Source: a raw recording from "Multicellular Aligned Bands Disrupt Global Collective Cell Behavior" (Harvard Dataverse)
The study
The authors confine primary pig aortic valve interstitial cells to circular collagen islands, nominally 400 µm across, microcontact-printed on polyacrylamide gels of about 20 kPa, and study how the cells organise collectively. The archive holds untreated islands, time-lapses and calcium-depleted islands as separate experiments.

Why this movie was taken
It is one of several islands imaged about daily with calcium depleted by 1 mM EDTA from either 24 or 48 h after seeding; this one is in the 48 h group. EDTA binds calcium, which cadherin-based cell-cell contacts need. Group is read from the authors' slides, dose from the paper; cell type is inferred, as files are unlabelled. Single panel, 20x phase contrast, grey, no fluorescent marker; 0.70 µm per pixel, field 694 µm. Three frames at one stage position: culture day 2 (0.0 h), day 3 (23.2 h) and day 4 (46.9 h). EDTA is inferred to be added just after frame 1 and kept to the end. Single cells cannot be followed between frames. Focus, contrast and position vary between visits; images are binned 2x2, background-flattened and not registered. No untreated island is shown alongside.

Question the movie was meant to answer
Does the arrangement of cells on the island change over the two days after calcium depletion begins at 48 h, and if so, how and where?

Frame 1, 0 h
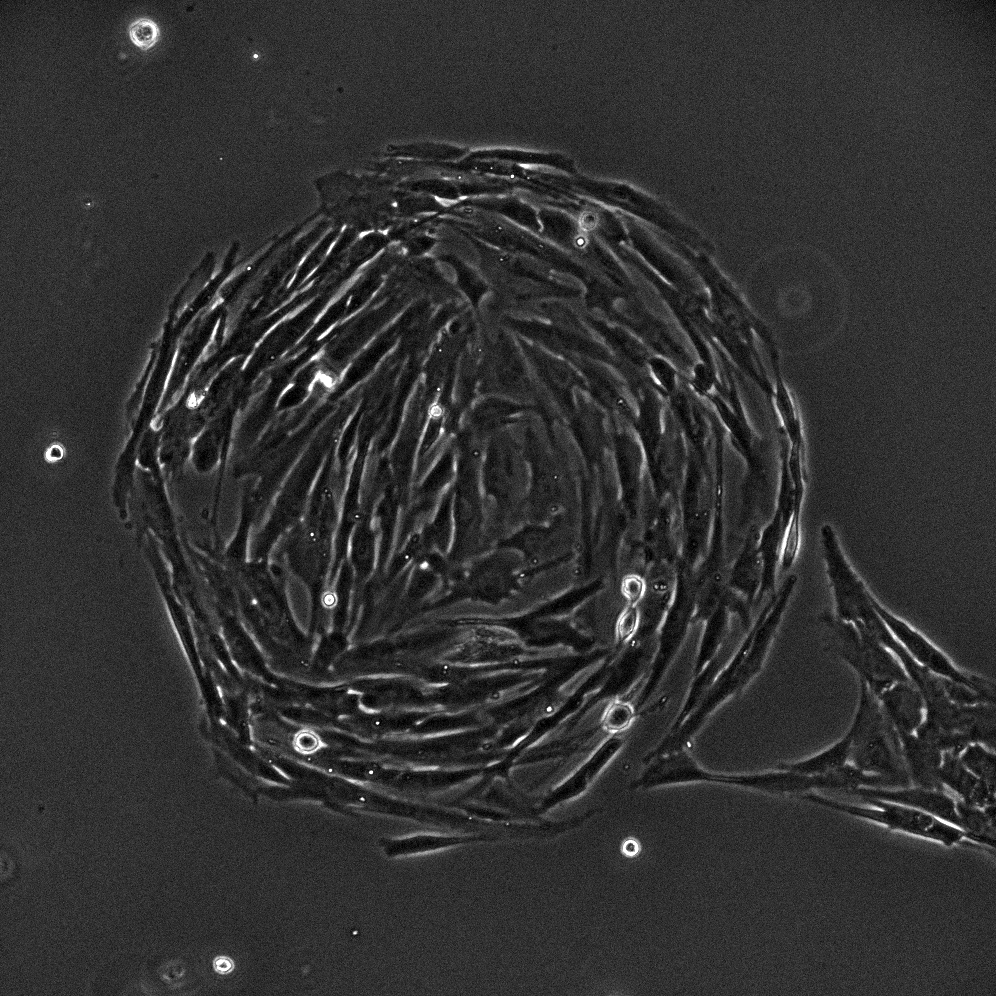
Aortic valve interstitial cells are the fibroblast-like cells that maintain the valve's matrix. Here they are confined to a collagen disc on a gel, where integrins can grip collagen but find little beyond its edge. Elongated, contractile cells tend to align with neighbours and boundaries through crowding, adhesion and traction, and cadherin junctions can transmit pull between them. EDTA will test how far this order depends on calcium-dependent contacts, although chelation can also weaken integrin adhesion and disturb calcium signalling.

At day 2, before the inferred EDTA addition, the cells already form a nearly continuous, organised sheet. Spindle-shaped cells wrap the rim in a band several cells deep, most clearly along the lower and right sides. Inside, many cells instead lie roughly parallel across the disc, fanning from a convergence point in the upper interior toward another at the lower left, where they meet the circumferential band. These are probably orientational defects, which confined spindle-shaped cells form in other systems (PMC8767198). Beside this stream, flatter, low-contrast cells occupy a less ordered patch, and small gaps remain near the rim. A few rounded cells could be dividing, loosely attached or dying. Cells around a neighbouring island reach toward this one, and one thin process already abuts its rim, so confinement is not perfect.

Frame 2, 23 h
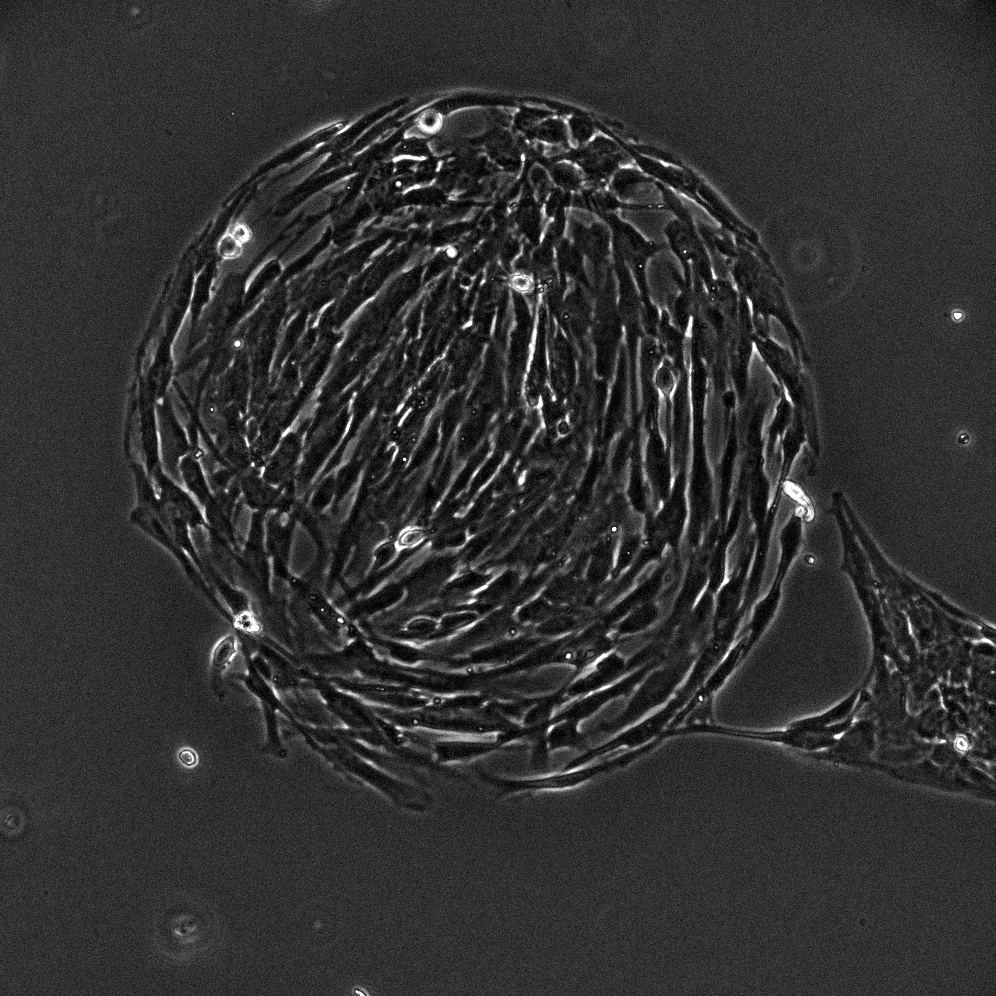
A day after the inferred EDTA addition, the sheet has neither dispersed nor rounded up as a whole; its cells appear more densely packed and align over more of the disc. Smooth area, meaning gaps plus very flat cells, drops from about 5% of the island to 1%. The flat patch beside the central stream now holds narrow, roughly parallel cells, so one stream spans most of the interior. It still converges at two ends, but the upper one lies about 50 µm nearer the rim. Division and crowding probably drive the filling, although retraction of spread cells could contribute.

The circumferential band breaks at the top, where the convergence has arrived: short, rounded or polygonal cells with small gaps replace the parallel rows there, beneath a thin outer strand. Weakened contacts could explain this, as could misaligned cells crowding at the convergence. At the lower left, the edge bends about 30 µm inside the island's circle, a sharper recess than the shallow flattening of day 2, and cells splay outward beside it. The process from the neighbouring island stays attached as a thin strand.

Alignment elsewhere does not collapse, perhaps because crowding and matrix adhesion sustain it, or because enough free calcium remains. In confined rat fibroblasts, chelating calcium with EGTA reduced cadherin contacts yet left boundary cells circumferential and single-cell traction unchanged (PMC8478414). Without an untreated island, EDTA's contribution cannot be separated from maturation.

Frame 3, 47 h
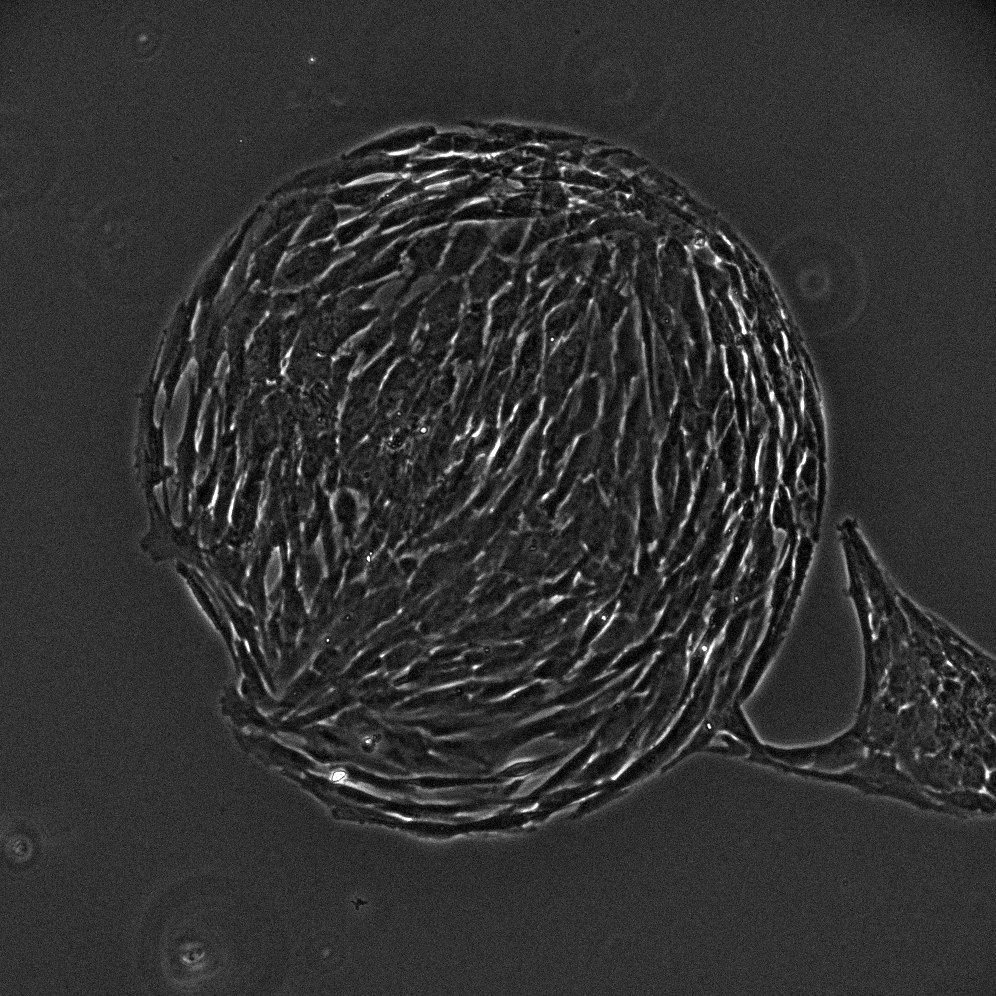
The island consolidates its pattern under the inferred calcium depletion instead of losing it. Cells have closed most gaps near the top and again run in several rows parallel to the edge, so the circumferential band wraps most of the perimeter. Loss of contacts there, if it occurred, was not lasting. The interior stream persists, about as well aligned as a day earlier. Its upper convergence has shifted roughly 95 µm to the right along the band, without coming closer to the rim. Crowding and realignment with the boundary probably displaced this defect, although single cells cannot be tracked.

At the lower left, the other convergence has moved outward, from about 100 to 45 µm inside the island's circle, and the stream now meets the recessed edge beside a protruding lip. The recess itself is no deeper than a day earlier, so the meeting is new rather than the indentation. Contractile pull focused there, or cells settling at an edge that was already irregular, could explain it. The splayed cells are no longer visible, and the bridge to the neighbouring island has roughly doubled in width at its neck. The island stays close to 500 µm wide, arguing against wholesale contraction. Matrix adhesion, crowding or residual calcium-dependent contacts could sustain this order, but without an untreated island EDTA's effect remains unresolved.

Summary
Aortic valve interstitial cells grip collagen through integrins and pull with their actomyosin. Confined to a disc, elongated cells must reconcile alignment with their neighbours and alignment with the edge. At 0 h, before the inferred EDTA addition, a circumferential band lay along much of the rim. An interior stream fanned between two convergence points beside a flatter, poorly ordered patch. By 23 h, narrow, roughly parallel cells filled that patch and the upper convergence lay nearer the rim, while short, rounded cells and small gaps interrupted the band at the top; at the lower left the edge was recessed and some cells splayed outward. By 47 h parallel rows had re-formed at the top, the stream still crossed the interior, and its lower-left end had reached the recess. Island width stayed near 490 to 500 µm. Division and crowding, with continued matrix adhesion, probably drove this consolidation, although individual divisions and movements were not followed.

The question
Yes, the arrangement changes, but towards wider order rather than dispersal. Between 0 and 23 h alignment spreads across the former central-right patch, and interior order rises then and holds. Between 23 and 47 h the upper band re-forms, the upper convergence shifts to the right along the rim and the lower-left convergence moves out to the recessed edge. The movie therefore answers clearly that change occurs and where, at daily resolution. It answers only partly what calcium depletion does: the disorder at the top and the splaying at 23 h could reflect weakened contacts, but both had largely resolved by 47 h. Other islands in the archive vary: one in this group opened wide gaps between its rim and interior by 23 h, and one treated from 24 h thinned to scattered cells by day 4. Another in this group, filmed from day 1, had already filled most of its gaps before EDTA. Without an untreated island, or a measure of free calcium or cadherin junctions, EDTA's effect cannot be separated from maturation.

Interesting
1. The two convergence points move apart, from very roughly 270 to 335 to 405 µm, the upper end approaching the rim first and the lower end later. Both have the winding of +1/2 defects, and in liquid-crystal models such defects separate and settle near a circular boundary (PMC5789434). I am fairly sure of the separation, less of the mechanism. Orientation mapping in hourly movies, with and without myosin inhibition, would test it.

2. The lower-left recess precedes the convergence that reaches it: the edge is about 30 µm inside the circle at 23 h, when the defect is still about 100 µm in, and no deeper at 47 h. Traction from the converging cells need not have made it; an irregular collagen edge or early detachment might draw the defect outward. A sister island already had a large bite in its edge before EDTA. The order is clear, the cause uncertain. Imaging the printed collagen, traction microscopy and many islands would show which leads.

3. The bridge to the neighbouring island is in place before EDTA, stays thin at 23 h and roughly doubles in width by 47 h, and its smooth concave edges suggest tension. Cells may sustain it through residual calcium-dependent contacts or deposited matrix. I am sure it thickens, unsure how. Cadherin and fibronectin staining, plus laser cutting to measure recoil, would distinguish these.

